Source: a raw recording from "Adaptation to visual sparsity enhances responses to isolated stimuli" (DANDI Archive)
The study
The authors image genetically targeted neurons of the motion-vision pathways in the optic lobe of living, head-fixed Drosophila viewing light and dark patterns. They ask whether and how ON (brightening) and OFF (darkening) pathway neurons adapt to stimulus sparsity, that is, whether contrast changes are rare and isolated or dense. The optic lobe is built of repeating columns; neighbouring columns serve neighbouring points of the visual field.

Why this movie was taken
It is one recording of many across cell types, not chosen for what it shows, and may be uneventful. Tm1 neurons (OFF-pathway medulla cells) express GCaMP6f (brighter = more calcium) in a 2-7-day-old female (w+; R41G07AD, UAS-GC6f; R74G01DBD/+). One plane. Top: fluorescence, background subtracted. Bottom: change from each pixel's median in this clip (grey none, white brighter, black dimmer). The clip is one minute, starting 8.0 min into a 13 min recording; 195 frames, each averaging 4 raw frames, about 0.31 s apart at the stated 13 frames/s (the file also carries a conflicting rate of 3). Stimulus identity and times are not recorded; no scale. Speckle is photon noise; paired black and white edges may be tissue motion; faint stripes may be stray stimulus light. Motion and bleaching were not further corrected.

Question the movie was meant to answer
Does calcium in Tm1 neurons change during visual stimulation, and if so where, when and in which direction?

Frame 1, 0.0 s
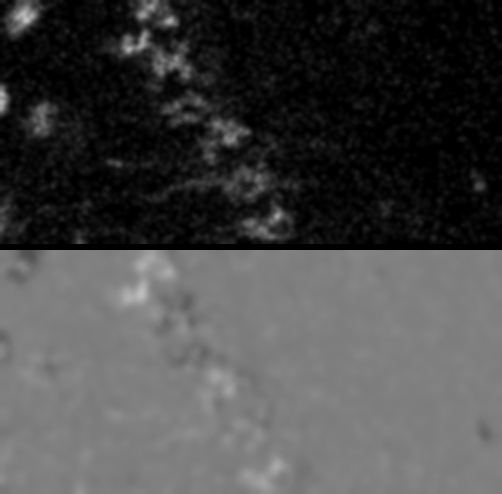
Each Tm1 neuron serves one optic-lobe column, so neighbouring cells report neighbouring points in visual space. From other work, Tm1 receives input chiefly from the lamina neuron L2, depolarises when its point darkens, and releases acetylcholine onto T5, the OFF motion detector. Depolarisation admits calcium through voltage-gated channels, which GCaMP6f reports with some delay. The experiment asks whether that response depends on how sparse or dense the contrast changes are.

Here a slanting row of ragged arbors, roughly one cluster per column, probably marks a single synaptic layer where Tm1 neurites branch. A thin neurite joins one of the lower clusters, as expected of a transmedullary cell linking layers. The compact profiles on the neurite's far side are probably arbors of another layer or cell bodies; one plane cannot settle which.

Calcium is already uneven: the two clusters at the upper end of the row, one midway and the lowest sit above their own clip median, whereas those between are near or slightly below it. Such column-to-column differences would fit local visual drive, but mixed light and dark edges in several profiles suggest slight tissue displacement too. With stimulus timing unknown, a single frame cannot say whether these columns are rising, falling or simply fluctuating.

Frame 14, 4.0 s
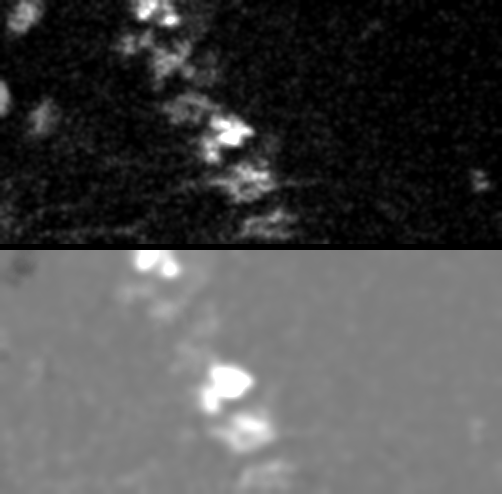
The Tm1 arbors are raising calcium column by column, on separate schedules. The lowest cluster roughly triples by 1.8 s, has lost about half its excess by 2.8 s and is near its median by 3.4 s. The second from the upper end also roughly triples, jumping within one frame at 2.2 s and clearing by about 3.1 s. The fifth then leads the next burst, strongly raised by 3.7 s, and one frame later it reaches about 4.5 times its median while the uppermost and sixth climb to about 3 times theirs; the rest rise less.

Each cluster brightens in place without a matching dark edge, so these are calcium changes rather than displacement. Rapid rise and slower decline fit calcium entry during depolarisation, then clearance, with GCaMP6f kinetics adding lag. Local darkening at those columns' points in space is the likeliest cause, although spontaneous activity cannot be excluded without stimulus times. The weak shared rise may mean broader drive or stray out-of-focus fluorescence.

The compact profiles beyond the neurite barely change, which suits cell bodies, where Tm1 calcium signals are probably weaker.

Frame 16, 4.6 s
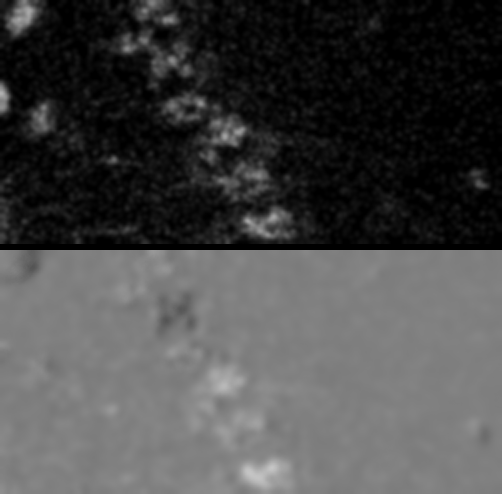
The active Tm1 columns are clearing their calcium while another column responds. The uppermost, fifth and sixth clusters lose much of their excess GCaMP6f signal by 4.3 s; by 4.6 s the uppermost is close to its median, the sixth only slightly above and the fifth still modestly raised. A drop this fast suggests that calcium entry stopped soon after 4.0 s, leaving pumps and buffers, plus the indicator's own decay, to set the tail.

Meanwhile the lowest cluster climbs to a clear peak near 4.3 s, its second transient so far, and is already falling at 4.6 s. Opposite trends in neighbouring columns argue against a shared focus or illumination change and favour separate local drive, probably darkening reaching that column's point slightly later. Three columns followed by one do not establish a moving stimulus.

The third cluster dips about 30% below its median by 4.6 s. Its median includes active moments, so this may simply be resting calcium, and a small tissue shift is also possible. Suppression by local brightening is less likely, since Tm1 terminals imaged elsewhere with GCaMP6f gave no calcium response to bright bars (PMC8371135).

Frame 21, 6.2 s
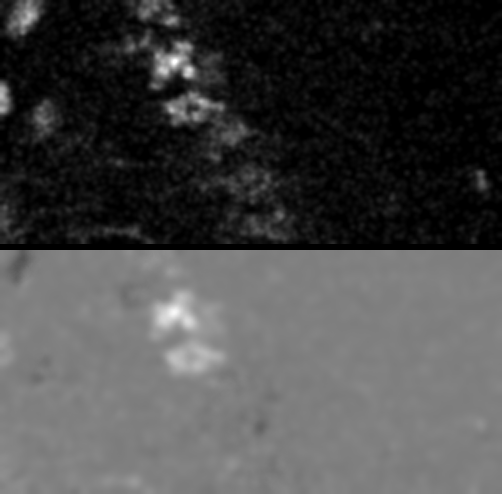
Calcium entry now moves to two neighbouring Tm1 columns that had stayed out of the earlier burst, after the others return to rest. The lowest cluster loses most of its excess by 4.9 s, and the fifth and sixth reach their medians by about 5.2 s. The fourth then starts rising at 5.8 s and is brighter at 6.2 s; the third jumps within one frame to become the strongest in the row. Both brighten across their whole arbors, while their neighbours stay near or slightly below median, so the drive is local, probably darkening at two adjacent points.

The third cluster had been dim since 4.6 s, for about 1.2 s, but not alone: the second and, more weakly, the uppermost fall below their medians too. At 5.5 s nearly every structure dims, cell bodies included, with mixed edges on the upper arbors, so a brief tissue shift contributes. The dip is therefore probably rest below a median raised by frequent activity, deepened by movement, rather than suppression of this one column. The fourth leading the third by about one frame could be staggered darkening or differing response strength.

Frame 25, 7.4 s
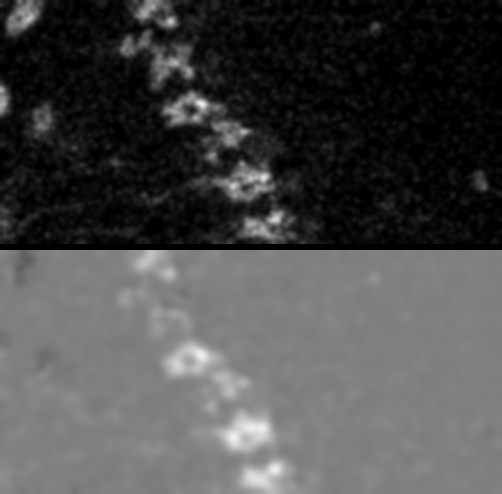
The Tm1 columns are passing through separate calcium transients again, now ending with several active together. The third cluster loses most of its excess within one frame, by 6.5 s, just as the lowest jumps; the lowest peaks near 6.8 s and is still above median at 7.4 s. The sixth stays near rest until 7.1 s, then climbs sharply, while the fifth rises modestly and the uppermost brightens.

The fourth cluster is the most telling: it returns to about its median by 6.8 s, then rises again at 7.1 s, ending somewhat brighter than in its first transient. Calcium entry can therefore restart within about a second without obvious weakening, probably because its point darkened again. Without stimulus times, this says nothing firm about adaptation.

The neurite joining the sixth cluster becomes clearer at 6.8–7.1 s, before the arbor does, but other neurites also change, so a small focus shift is as likely as calcium and may add to the weaker shared rises.

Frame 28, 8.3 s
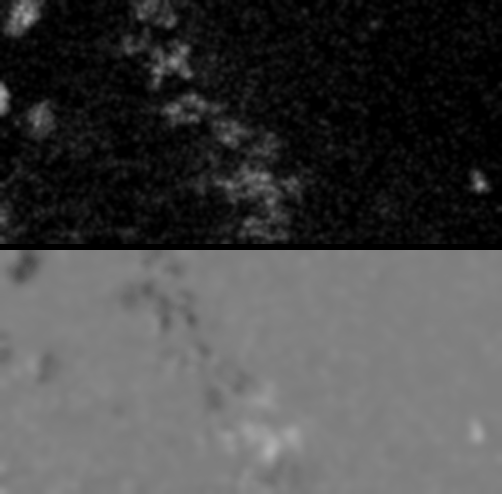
The Tm1 columns are ending their joint burst, and calcium falls nearly everywhere within about 0.6 s. At 7.7 s the sixth and uppermost clusters are still at or near their peaks, while the fourth and lowest are already falling. By 8.0 s most are close to median, only the sixth is clearly raised, and the third has dropped below. Staggered peaks followed by a shared fall would fit separate local darkenings that all ended, leaving the cells to clear their calcium.

At 8.3 s the sixth's own arbor is nearly at rest, but the tissue beside it, normally faint, more than doubles in signal, and a dim patch between the fifth and sixth is also raised. The cell bodies hold their position, so dimmer Tm1 arbors lying partly in the plane are probably gaining calcium as the main row clears. The cell bodies also dim slightly, so a small change of depth may contribute.

The small isolated profile far from the row brightens by about half in the same frame. It could be a neurite in another layer gaining calcium, but a single weak flash cannot exclude drift into the plane.

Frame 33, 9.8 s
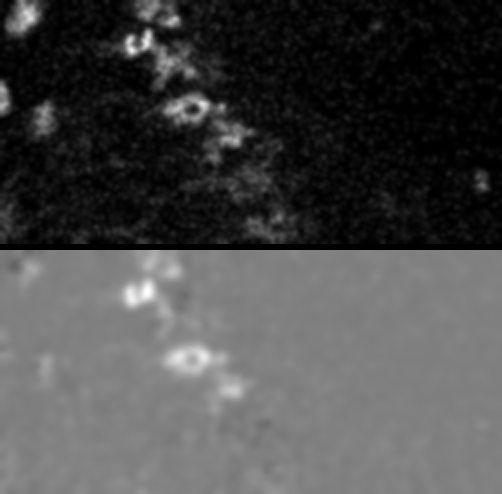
After about a second of quiet, several Tm1 columns admit calcium again, this time mainly in the upper and middle row. The sixth cluster's leftover excess fades by 8.9 s, and most arbors stay near or below median through 9.2 s. The second cluster then starts rising at 9.5 s and is strongly raised at 9.8 s, when the fourth jumps within one frame and the fifth and uppermost rise less. The sixth and lowest stay near rest, so refocusing alone cannot explain this. Near-simultaneous darkening at several points, reaching the second column slightly earlier, is the likeliest cause.

The second cluster reaches nearly three times its median, much as it did at 2.2 s, so this column repeats a response of similar size. The fourth brightens as a ring around a dark core, probably Tm1 branches encircling unlabelled processes of the same column.

During the quiet, at 9.2 s, the isolated profile flashes by about two thirds and a faint patch between the fifth and sixth arbors brightens with it, while the main arbors stay low. Shared timing in two separate places favours calcium in dimmer Tm1 neurites over drift.

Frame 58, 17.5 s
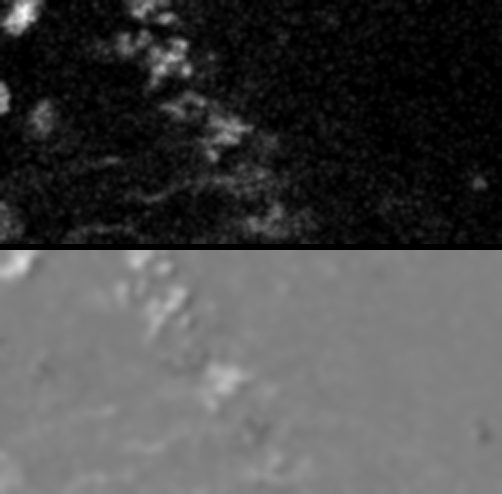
The Tm1 columns stay active almost throughout, first in a sustained response, then in a series of bursts. The fourth holds roughly 2.2 to 2.8 times its median from 9.8 to 10.8 s before clearing, while the uppermost peaks at 11.1 s and is back at rest by 12.3 s. At 11.7 s the lowest and fifth reach about 2.5 times their medians together with the second and, less strongly, the third. The lowest then stays raised until about 15.7 s, in contrast to the brief transients elsewhere, so its drive was probably repeated or prolonged.

The fifth is strongest at 14.8 s, about four times its median, with the uppermost, fourth and lowest roughly doubled, and it rises again at 15.7 s. At 16.3 s the second, third and fourth are all high. These overlapping groups probably saw darkening at several neighbouring points, and with contrast unknown their sizes say nothing about adaptation. The sixth, active earlier, rises by no more than about a third, so its column was little driven.

By 17.5 s the fourth is at rest and the third much reduced. Several thin neurites, including the one to the sixth cluster, appear without a rise in its arbor, and mixed edges mark the third: tissue displacement, not calcium, probably explains these.

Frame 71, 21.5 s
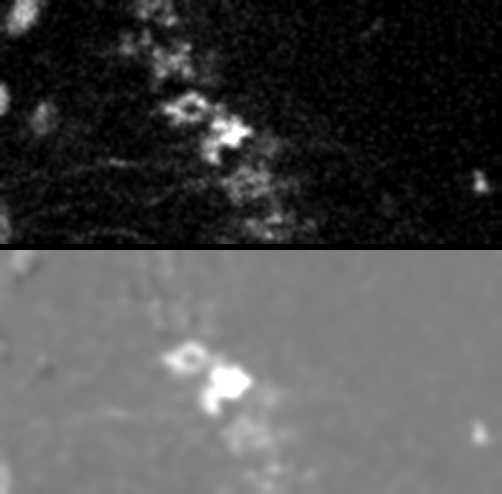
The Tm1 columns run through modest, changing calcium responses, then two neighbours respond very strongly. The row is near or below median at 18.2 s. The sixth rises first, at 18.5 s, and the fourth and fifth join it at 18.8 s. By 19.7 s most have cleared, and at 20.0 s every arbor except the sixth rises together, the uppermost, second and fifth by three quarters or more. All are back near or below median at 20.9 s. The sixth and fifth then double by 21.2 s, and at 21.5 s the fifth jumps to about four times its median with the ringed fourth more than doubled. The sixth's earlier silence was therefore not lasting loss of responsiveness.

Such rapid calcium entry in place probably reflects darkening at adjacent points. Its size does not show recovery from adaptation: both columns had been active shortly before, and contrast is unknown.

The third dips repeatedly between rises, once while the fourth is raised, fitting rest below a raised median.

The isolated profile also more than doubles at 21.5 s without a paired dark edge, in step with the faint patch between the fifth and sixth. Calcium in a Tm1 neurite, perhaps a deeper branch, is again likelier than drift.

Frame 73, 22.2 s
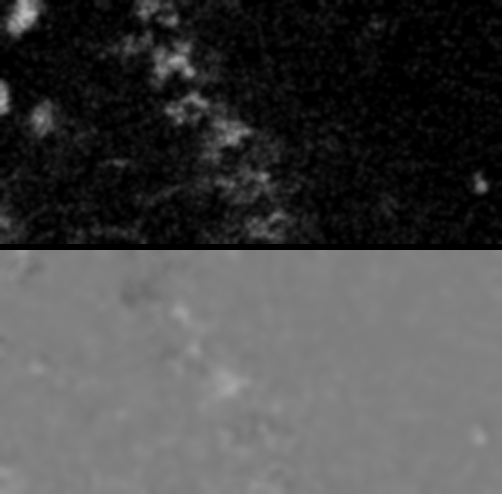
The fourth and fifth Tm1 columns stop admitting calcium soon after 21.5 s and clear nearly all of it within about 0.6 s. Both lose more than half their excess by 21.8 s, and at 22.2 s the fourth is close to its median while the fifth keeps a faint surplus. This steep drop and short tail fit a brief depolarisation followed by extrusion and buffering, with GCaMP6f's own decay probably setting much of the apparent rate. The fifth started highest, so its longer tail need not mean slower clearance. The sixth also returns to rest.

The isolated profile declines alongside them and is only slightly raised at 22.2 s, as does the faint patch between the fifth and sixth arbors. Its shared time course further supports calcium in a Tm1 neurite. Because the patch has now flashed with it more than once, the patch's neuron is a likelier partner than either of the bright columns, though one plane cannot show a connection.

The second cluster falls slightly below median from 21.8 s, through reduced calcium entry or slight displacement. The third's small bright patch at 22.2 s is too weak to call a response.

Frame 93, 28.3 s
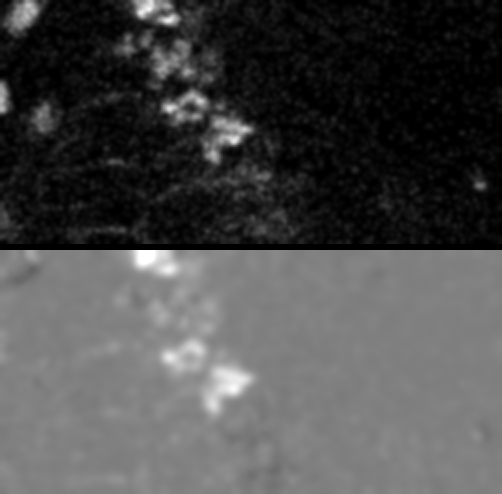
The Tm1 columns fire two more bursts, fall into a row-wide lull, then three of them admit calcium strongly. The third rises alone at 22.5 s, and at 23.4 s it and the uppermost and fourth all more than double, with the fifth less raised. The fourth is high again at 24.3 s, with the uppermost, and the lowest moderately raised. By 25.2 s nearly all are at rest, and apart from a small rise of the third at 25.5 s the row stays below its median until about 27.7 s. That probably shows the calcium floor between responses, since medians include activity. Mixed edges and dimmed cell bodies at 27.1 s mark a brief tissue shift there.

The fifth leads out of the lull at 28.0 s, and at 28.3 s the uppermost, fourth and fifth are strongly raised while the sixth and lowest stay dim, so local darkening is likelier than refocusing. Large responses after quiet would fit recovery from adaptation, but contrast is unknown.

The isolated profile nearly doubles at 25.8 s, in the lull, with the faint patch between the fifth and sixth also raised, yet stays at median through the strong fourth and fifth responses. It therefore probably belongs to neither of those columns.

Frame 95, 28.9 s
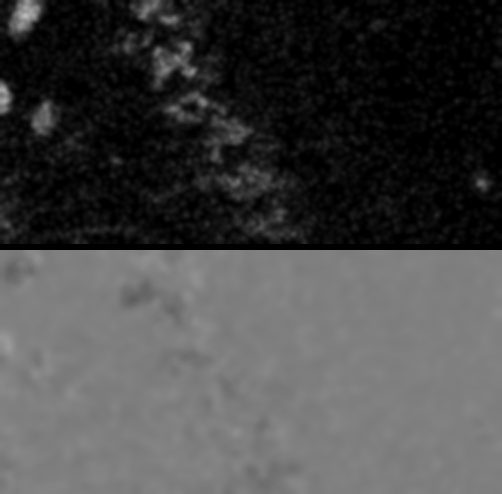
The three active Tm1 columns stop admitting calcium and clear nearly all of it within about 0.6 s, but not in step. By 28.6 s the fifth cluster has lost most of its excess and the fourth roughly half, while the uppermost stays strongly raised; it then drops to about its median within one frame. The uppermost column's drive probably ended slightly later, as expected if each cell follows its own point in space. The fifth, which kept the longer tail after 21.5 s, now falls faster than the fourth, so decay order probably reflects when entry ends rather than a fixed clearance rate in each column.

The second and third clusters lose their weak rise and dip below median by 28.6 s, while the uppermost is still high. Reduced calcium entry or rest below a raised median would explain this, with a small tissue shift possibly contributing. By 28.9 s the whole row is quiet, and the isolated profile shows no clear response.

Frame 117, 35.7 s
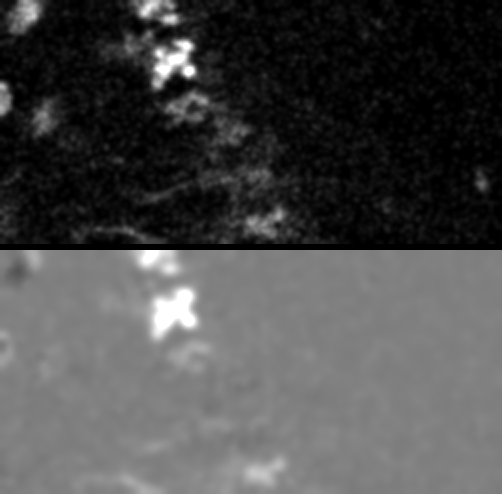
The Tm1 columns leave the lull through separate transients, then the third column responds strongly three times in under three seconds. The second roughly doubles at 29.5 s with a smaller rise in the fifth, and the uppermost jumps to nearly three times its median at 30.8 s, with the third modestly raised; both are near rest by 31.4 s. The third then jumps within one frame at 32.9 s, and at 33.5 s it is still high with the fourth and fifth moderately raised. The lowest peaks nearly alone at 34.2 s, the third more than doubles again at 34.8 s, clears within one frame, and at 35.7 s reaches about three times its median, with the uppermost also strong and the lowest nearly doubled.

The third's last response is at least as large as its first, which argues against lasting depletion of this column; stronger or longer darkening could explain it, but contrast is unknown.

At 34.5–34.8 s a compact profile and a thin arched neurite beside it brighten together, by about half and nearly threefold. They are probably a Tm1 cell body and its fibre. Other neurites sharpen at 35.7 s while the sixth arbor stays at rest; a small focus change could add there, though it cannot explain the third's whole-arbor rise.

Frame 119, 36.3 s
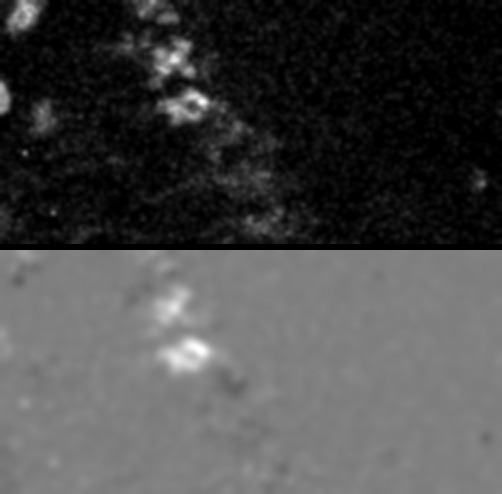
The Tm1 columns hand over activity between neighbours: calcium falls in the third while it builds in the fourth. The fourth, only weakly raised at 35.7 s, climbs over the next two frames to become the strongest in the row, its ring-shaped arbor brightening in place. Meanwhile the third declines at each step but stays clearly raised. At 6.2 s the fourth led the third; here it follows, so a fixed difference in response speed is unlikely and the order probably reflects when each column's point darkened. One such handover does not establish motion.

The uppermost and lowest clusters return to near their medians, and the fifth dips slightly below. The third lost most of its excess within one frame after 6.2 s, so its longer tail now probably reflects a larger calcium load or later-ending entry.

The neurites fade again while the cell bodies barely move, so falling calcium or a small change of depth explains this better than sideways displacement.

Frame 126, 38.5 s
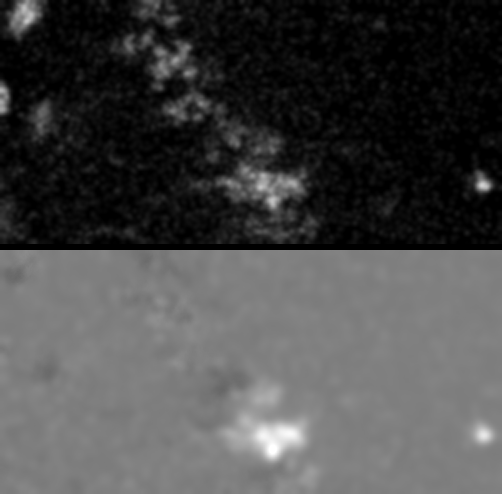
The Tm1 columns fire one more burst around the third, fall quiet, then calcium rises in tissue beside the sixth that had been dim. The third drops to about its median by 36.6 s, yet at 36.9 s it more than doubles once more, with the fourth, fifth and lowest moderately raised. This is smaller than its 35.7 s response but comparable to that at 34.8 s. Repeated large responses within about four seconds argue against rapid depletion, though unknown contrast leaves adaptation open. By 37.5 s all are near rest.

From 38.2 s a normally faint arbor beside the sixth climbs, reaching about seven times its median at 38.5 s, while the sixth itself only doubles. The patch between the fifth and sixth and the isolated profile each nearly triple in the same two frames. The cell bodies hold their position and the other arbors stay close to median by 38.5 s, so a change of plane is an unlikely cause. Calcium entry in neighbouring Tm1 neurons only partly in the plane fits better.

The patch and the isolated profile have now flashed together repeatedly, and may be two branches of one Tm1 neuron in different layers, a guess this plane cannot confirm. The arbor beside the sixth is probably a separate cell.

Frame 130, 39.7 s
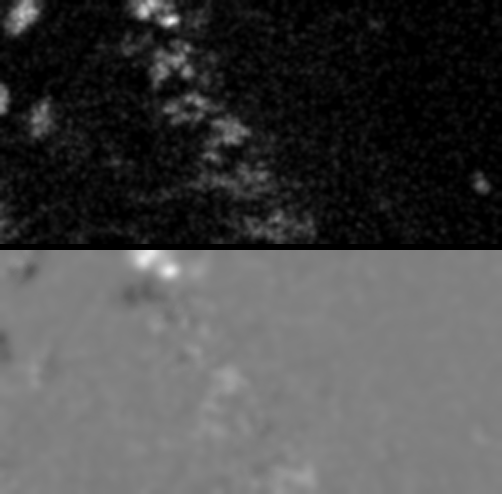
The Tm1 columns take brief turns admitting calcium while the sixth and the brighter arbor beside it clear their loads. The sixth stays high at 38.8 s, is roughly halved by 39.1 s and is near its median by 39.4 s; the neighbouring arbor falls by roughly half or more at each of those steps. Meanwhile the lowest rises to a moderate peak at 39.1 s alongside the third, the fifth follows at 39.4 s, and the uppermost jumps strongly at 39.7 s. The third and fifth each lose most of their excess within about one frame, so their drive was probably brief. The order skips the fourth, which stays near or below its median. A single dark edge sweeping along the row is therefore unlikely; scattered local darkening fits better.

The isolated profile drops faster than the sixth, losing about two thirds of its excess by 38.8 s, and the patch between the fifth and sixth falls in step with it. This keeps those two paired and sets them apart from the sixth.

The second stays below its median from 38.8 s; reduced calcium entry or displacement could explain that.

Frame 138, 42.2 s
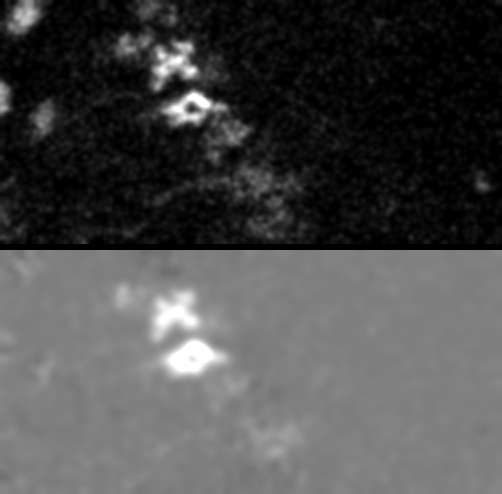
The Tm1 columns settle into a lull of about a second, then the third and fourth admit calcium in quick succession. The uppermost is already falling at 40.0 s and at rest by 40.6 s. The third is below its median from 40.0 to 41.5 s, then is one of the brightest arbors sampled at 41.8 s, with the fifth moderately raised. By 42.2 s the third has begun to clear, while the fourth has gone from near rest to the strongest in the row within one frame.

The third leads the fourth, as around 36 s but not at 6.2 s, so successive darkening at adjacent points remains likelier than a fixed lag.

The third's dip before a large response recalls 4.6–6.2 s, but its strong responses at 32.9, 35.7 and 36.9 s followed no such dip. Here it falls about as low as in the row-wide lull near 27 s. Rest below a raised median is therefore likelier than suppression by brightening, which other work did not find in Tm1 calcium (PMC8371135).

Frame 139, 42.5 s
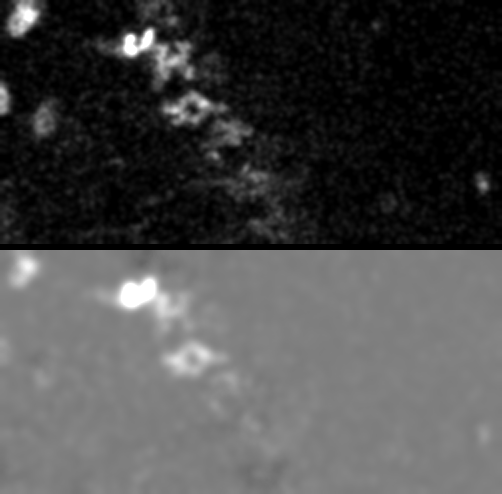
The second Tm1 column now admits calcium abruptly as its two neighbours clear theirs. Only one side of its arbor was weakly raised at 42.2 s; one frame later both lobes are the brightest in the row. The fourth loses well over half its excess in that step and the third falls further, though both remain above median. Calcium peaked in the third, then the fourth, then the second, so activity jumped back past its starting column. Separate darkenings at neighbouring points fit this better than one dark edge sweeping along the row.

A faint process leading from the second cluster toward the compact profiles also brightens, and one of those profiles rises clearly, without a strong dark edge. This qualifies my earlier view that they barely change: calcium may have reached a Tm1 cell body, perhaps this column's own. The brightening is uneven, however, and displacement remains possible. The isolated profile rises slightly, while the lowest cluster dips just below median.

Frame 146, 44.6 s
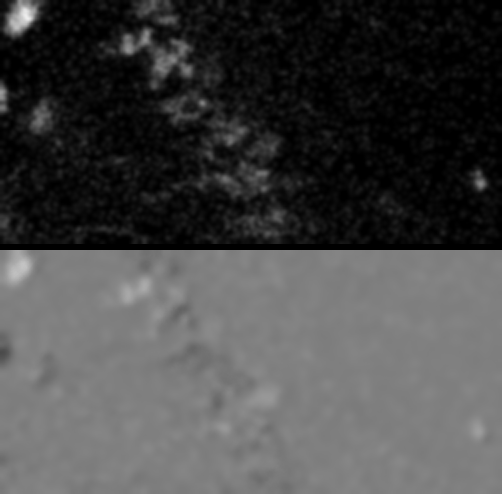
The second Tm1 column holds a large calcium load, clears it, then admits a smaller amount. Its arbor is strongest at 42.8 s, still high at 43.1 s and near median by 43.7 s, but both lobes rise again at 44.0–44.3 s and are fading at 44.6 s. Renewed darkening probably restarted entry; the smaller response could reflect adaptation, but also weaker contrast.

The compact profile that brightened with this arbor peaks at 42.8 s too, yet stays clearly raised at 43.7 s and declines only gradually. The other compact profiles stay near median or dip, and a faint process points toward it from the arbor until 43.1 s. This strengthens the idea of a Tm1 cell body, probably this column's own, since a soma's low surface-to-volume ratio would slow clearance. A small displacement could still contribute.

The third rebounds at 42.8 s before clearing, and the sixth rises weakly at 43.1 s. Mixed edges at 44.6 s suggest slight movement.

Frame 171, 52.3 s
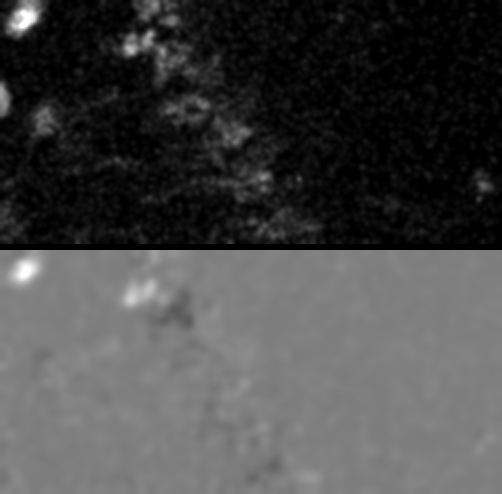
The second Tm1 column keeps responding, and its presumed cell body stays loaded with calcium. The arbor nearly triples at 45.2 s and more than doubles at 46.5 s, with the lowest also nearly doubled at 45.2–45.5 s. It then rests at or below median from 47.4 to 50.5 s, more than doubles again at 51.4 s and is still strong at 52.3 s. The compact profile steps up with these responses and holds about half above its median through 46.5 s, sinks to near median by about 50.2 s over the arbor's rest, and climbs back to about the same level by 52.3 s. It does not follow the third's smaller rise at 49.8 s, which strengthens its link with the second column. Decline over several seconds fits slow somatic clearance, though its crescent-shaped excess at 49.8 s shows displacement contributes.

The second and third columns swap states between 49.8 and 52.3 s, probably through separate darkenings. The uppermost, quiet for most of ten seconds, more than doubles at 51.4 s.

The isolated profile and the patch between the fifth and sixth arbors brighten together at 44.9, 46.5 and 51.1–51.4 s while the sixth stays near rest. Two branches of one neighbouring Tm1 neuron, partly in plane, would explain this.

